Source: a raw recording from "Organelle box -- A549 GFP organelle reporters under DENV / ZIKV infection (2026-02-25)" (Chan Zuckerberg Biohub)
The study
Live A549 human lung adenocarcinoma cells, each well carrying one GFP-tagged organelle marker (EDC4, MAP1LC3B, NCLN, ATP1B3 or GOLGA2), are imaged in 3D every 6 h on a spinning-disk confocal under four conditions: two uninfected replicate wells, Dengue virus and Zika virus.

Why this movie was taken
It is one of 17 uninfected control fields for the NCLN marker (wells A3 and B3), for comparison with 9 Dengue (C3) and 8 Zika (D3) fields. This field is from well A3; no virus was added. Left panel: GFP-tagged NCLN, a marker for endoplasmic reticulum, as a maximum projection that may not span the cells' whole depth, shown reduced in size with gamma 0.7 and fixed contrast; the brightest parts can saturate. Right panel: label-free phase of the same field, one plane, reconstructed from brightfield. Scale 0.352 µm per pixel. Only 4 frames, at 0, 6, 12 and 18 h after the first, so cells can move, divide or detach unseen between frames. Filming began a few hours after virus was added to the infected wells. No added correction for bleaching, drift or focus. Fields of one well may overlap and are not independent replicates. The field was not chosen for what it shows.

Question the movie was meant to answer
In uninfected cells, what do the NCLN-GFP signal, cell shape and cell number look like over 18 h, and does any of it change, as a baseline for the infected wells?

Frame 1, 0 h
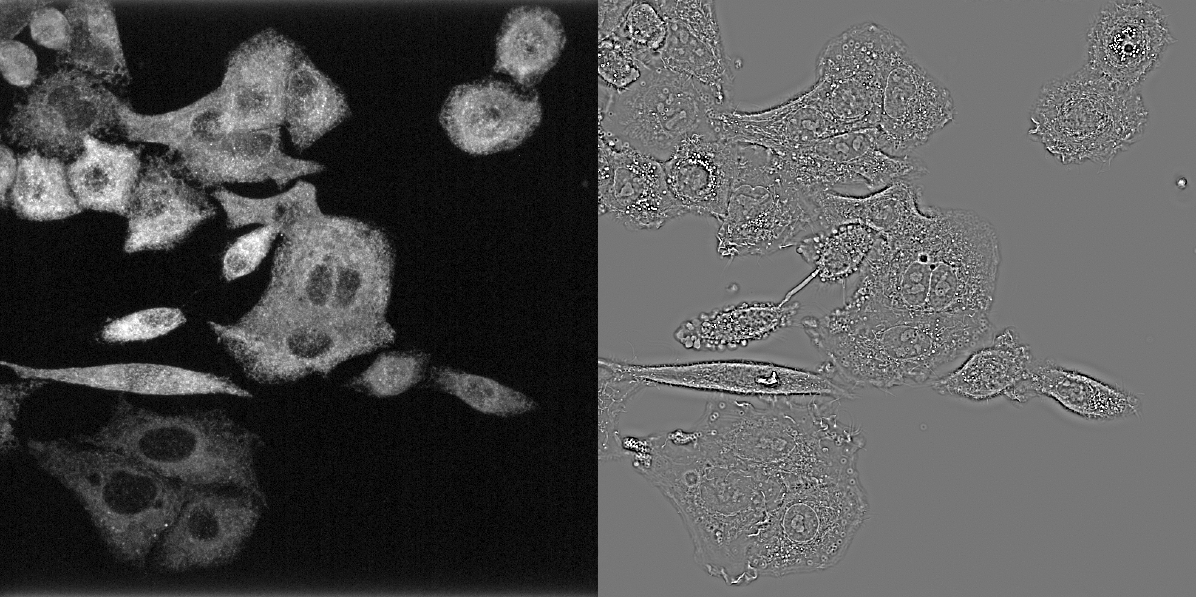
These A549 cells, an epithelial-like lung adenocarcinoma line, carry GFP on NCLN (nicalin), an ER membrane protein. In other work, nicalin joins NOMO and TMEM147 in a complex behind the Sec61 channel that helps multi-spanning proteins insert into the membrane. The ER runs from the nuclear envelope to the cell edge, so the marker reports where that membrane lies. Dengue and Zika are known to remodel the ER into replication compartments; this uninfected field shows how much the ER, cell shape and cell number vary without virus.

The culture is now sub-confluent, with room to spread and divide. Roughly two dozen cells form flat islands, with small spindle-shaped cells and a separate pair nearby. NCLN fills the cytoplasm as a fine granular mesh, thinning toward spread margins and leaving most nuclei as dark ovals, as expected for ER. Signal differs between neighbours: compact cells are bright and the broad, flat trio is dim, probably from both cell thickness in the projection and unequal expression. One island has two closely apposed nuclei, perhaps a binucleate cell or recently divided daughters. In phase, a thin strand joins two compact, bright cells; it could be a leftover division bridge or a retraction fibre. No cell is clearly in mitosis.

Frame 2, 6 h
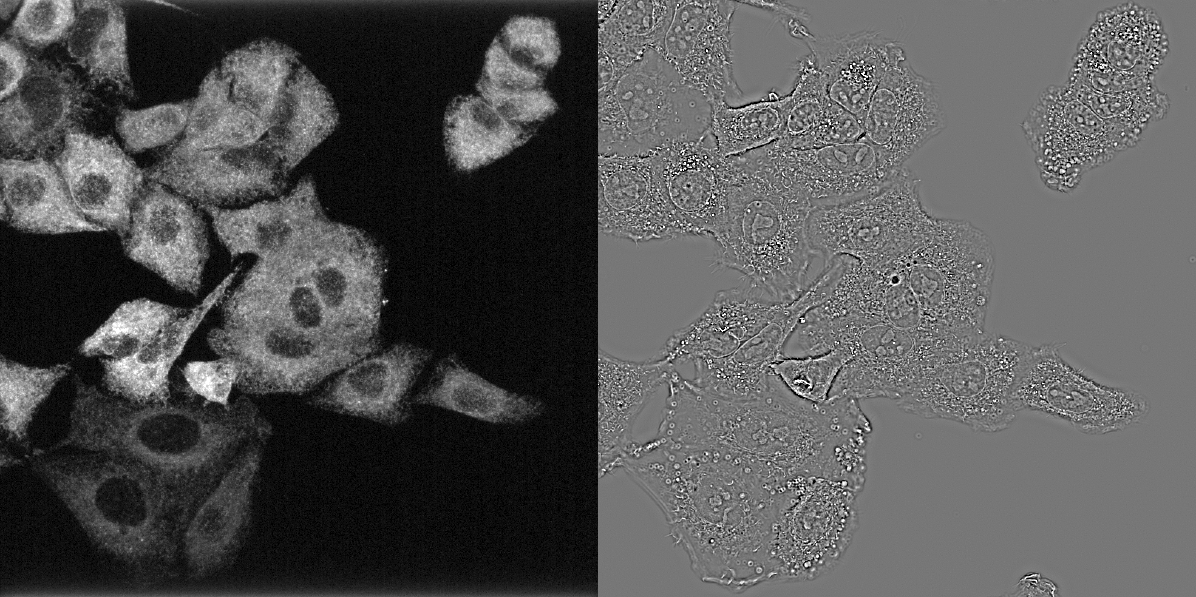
The cells keep migrating, spreading and probably dividing, while the ER marker stays a fine mesh throughout the cytoplasm with no new bright clusters. The isolated pair is now an island of four smaller cells that covers only slightly more ground than the pair did, most simply explained by both cells dividing unseen, although arrivals cannot be excluded. Where the two compact, strand-linked cells lay, two spread cells, one with a long trailing process, now sit together. The small bright cell beside them carries a phase-bright clump like the one on the spindle cell at 0 h, so it may be that cell drawn in; identities and a division here remain uncertain.

Several cells of the crowded islands have flattened, so their nuclei stand out more clearly from the ER, though a focus shift could add to this. The two apposed nuclei still lie together with a line of NCLN signal between them and no clear cell border, which favours a binucleate cell over separating daughters. The broad trio remains dim, so brightness differences between cells persist for hours without infection. The trio's smallest cell has drawn in, and in phase its edge, like that of the isolated island, is now beaded with vesicles or blebs. The strand-linked cells had such edges at 0 h and their apparent successors are now spread, so beading need not mean that a cell is dying.

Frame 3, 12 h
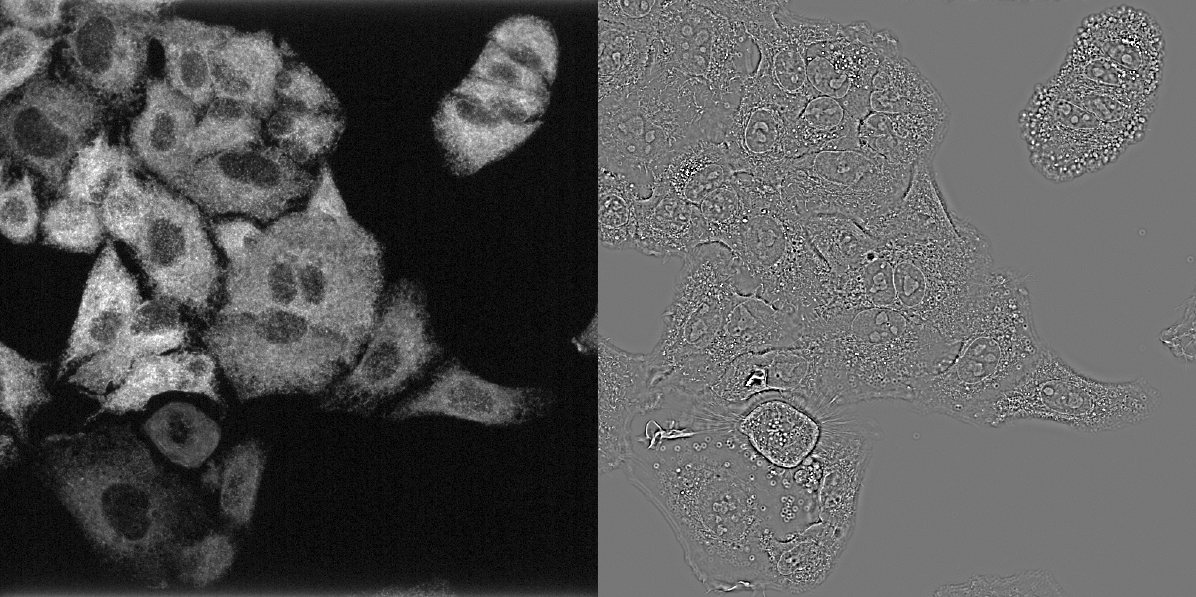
The culture keeps growing and closing its gaps, and one cell now appears to be in mitosis. In the dim trio, the upper cell has lost its broad, flat shape and become round, about 22 µm across, with fine retraction fibres radiating from it in phase. NCLN now surrounds a small, irregular dark centre instead of a large oval nucleus. This fits ER kept out of the chromosome and spindle region, as known from other mitotic cells (PMC9066052), but without a DNA marker the stage is uncertain. Its signal is brighter than when spread, probably because the cell is thicker.

Beside it, two small cells occupy the place of the trio's third cell, suggesting an unseen division. Smaller cells also crowd the islands further up, through division, migration or both. The small bright cell has apparently spread. The isolated island still holds four cells; it has not shrunk but has pulled into a smoother, more rounded outline, and vesicles or blebs now bead most of its edge, so its cells hold together rather than scatter. The paired nuclei remain together, strengthening the binucleate reading. NCLN stays a fine mesh in interphase cells, without new large clusters.

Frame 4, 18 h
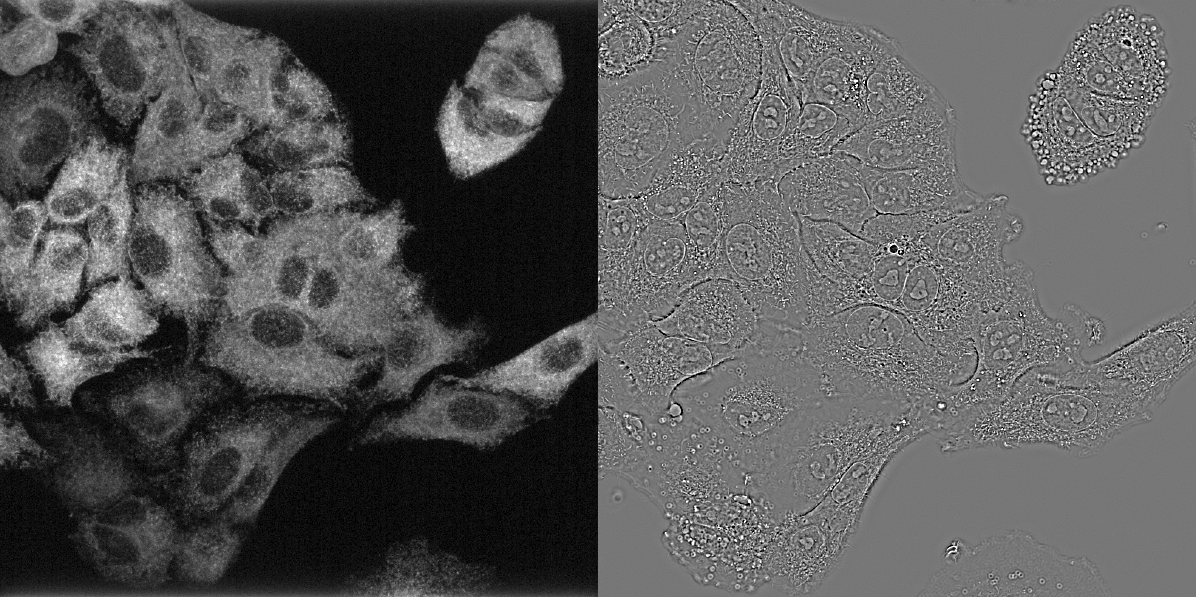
The culture continues to divide and spread, and the cell that was round at 12 h has probably completed mitosis. Its place is now taken by flat, dim cells with interphase nuclei. Two of them are plausible daughters that kept the parent's low NCLN level, although neighbours moved too, so exact lineage is uncertain. Where the neighbouring broad, flat cell had one large nucleus, two smaller nuclei now lie side by side with a line of NCLN between them. The broad cell may therefore have divided as well, although the pair could belong to cells that moved in. Phase shows dense vesicles over and around these two nuclei; their nature is unknown, but they arise here without virus.

Higher up, the cell with a large elongated nucleus is no longer recognisable, and NCLN outlines smaller nuclei there. Phase still shows one large outline with several nucleoli, so overlap between cells is as possible as another division. The islands have spread into each other, and an elongated cell has come in from outside the field and touched the spread cell at the island's tip. The isolated island keeps its four cells and beaded edge. The paired nuclei remain together after 18 h, further favouring binucleation.

NCLN remains a fine mesh, with clear rims around several nuclei, as expected where ER joins the nuclear envelope; focus may contribute. The baseline is therefore rising cell number and changing shape, without new large ER clusters.

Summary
NCLN-GFP marks the ER, a membrane network continuous with the nuclear envelope that reshapes as a cell spreads, rounds or divides. At 0 h, roughly two dozen A549 cells form loose islands, and NCLN makes a fine mesh around dark nuclei. By 6 h, the isolated pair has become four smaller cells on little more ground, probably through two unseen divisions, and several cells in the crowded islands have flattened. By 12 h, smaller cells crowd the upper islands. One dim, formerly flat cell is round, with retraction fibres and NCLN around a small, irregular centre, as expected in mitosis. By 18 h, flat cells with interphase nuclei occupy its place, so it has probably divided, and two smaller nuclei lie where its broad neighbour had one, perhaps a further division. The islands have largely joined, and an elongated cell has entered from outside and made contact. Growth, migration and spreading thus change each cell's thickness and neighbours, while the interphase ER keeps its mesh. The 6 h gaps leave most lineages and the exact division count unknown.

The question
The movie answers this partly. In this field, NCLN stays a fine cytoplasmic mesh in all four frames, with no new large clusters; a measure of coarse bright patches falls over the 18 h here and in two other uninfected fields, but rises in a Zika field where clusters are plain to see. Brightness varies widely between cells. Some bright cells dim as they flatten, and the dim cell brightens as it rounds (12 h). Mean NCLN signal over the covered area is about a tenth lower at 18 h than at 0 h, while the isolated island does not dim after 6 h, so bleaching is not evident; spreading or dimmer cells could explain the fall. Shape changes through spreading, rounding and packing, and cells cover about half the field at 0 h and about 70% at 18 h. A hand count gives roughly 28 nuclei at 0 h and just over 40 at 18 h, including cells that came in at the edges, so both division and migration probably contribute and no growth rate follows. One field from one well cannot show how much uninfected wells vary, although the two other fields, one from the second well, also filled in. Limited resolution and the projection could hide small ER changes.

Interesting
1. Two nuclei share one broad cell in every frame, with NCLN between them and no clear border. This favours a binucleate cell, perhaps from failed cytokinesis or fusion; confidence is fairly high. A membrane and DNA stain would test it, and minute-scale imaging would show how such cells arise.

2. The lower cells remain dimmer than most neighbours, and the plausible daughters of the round cell have about half the field's average NCLN signal at 18 h. NCLN-GFP level may be inherited through division, but thickness also affects brightness; confidence is low to moderate. Tracked lineages with volume-corrected 3D intensity would test it.

3. The isolated island stays together and grows only slowly in area after 6 h, while other islands flatten and merge. Its phase beading, heaviest at one end at 6 h, lines most of its edge by 12 h and persists at 18 h. Beaded edges also occur on the strand-linked cells at 0 h and on one dim cell at 6 h, whose apparent successors spread. The beads could be blebs, vesicles or lipid droplets, reflecting strong cell-cell cohesion, poor adhesion or stress. The difference is clear, but its cause is not. Membrane, lipid and viability dyes, with adhesion staining, would separate these.

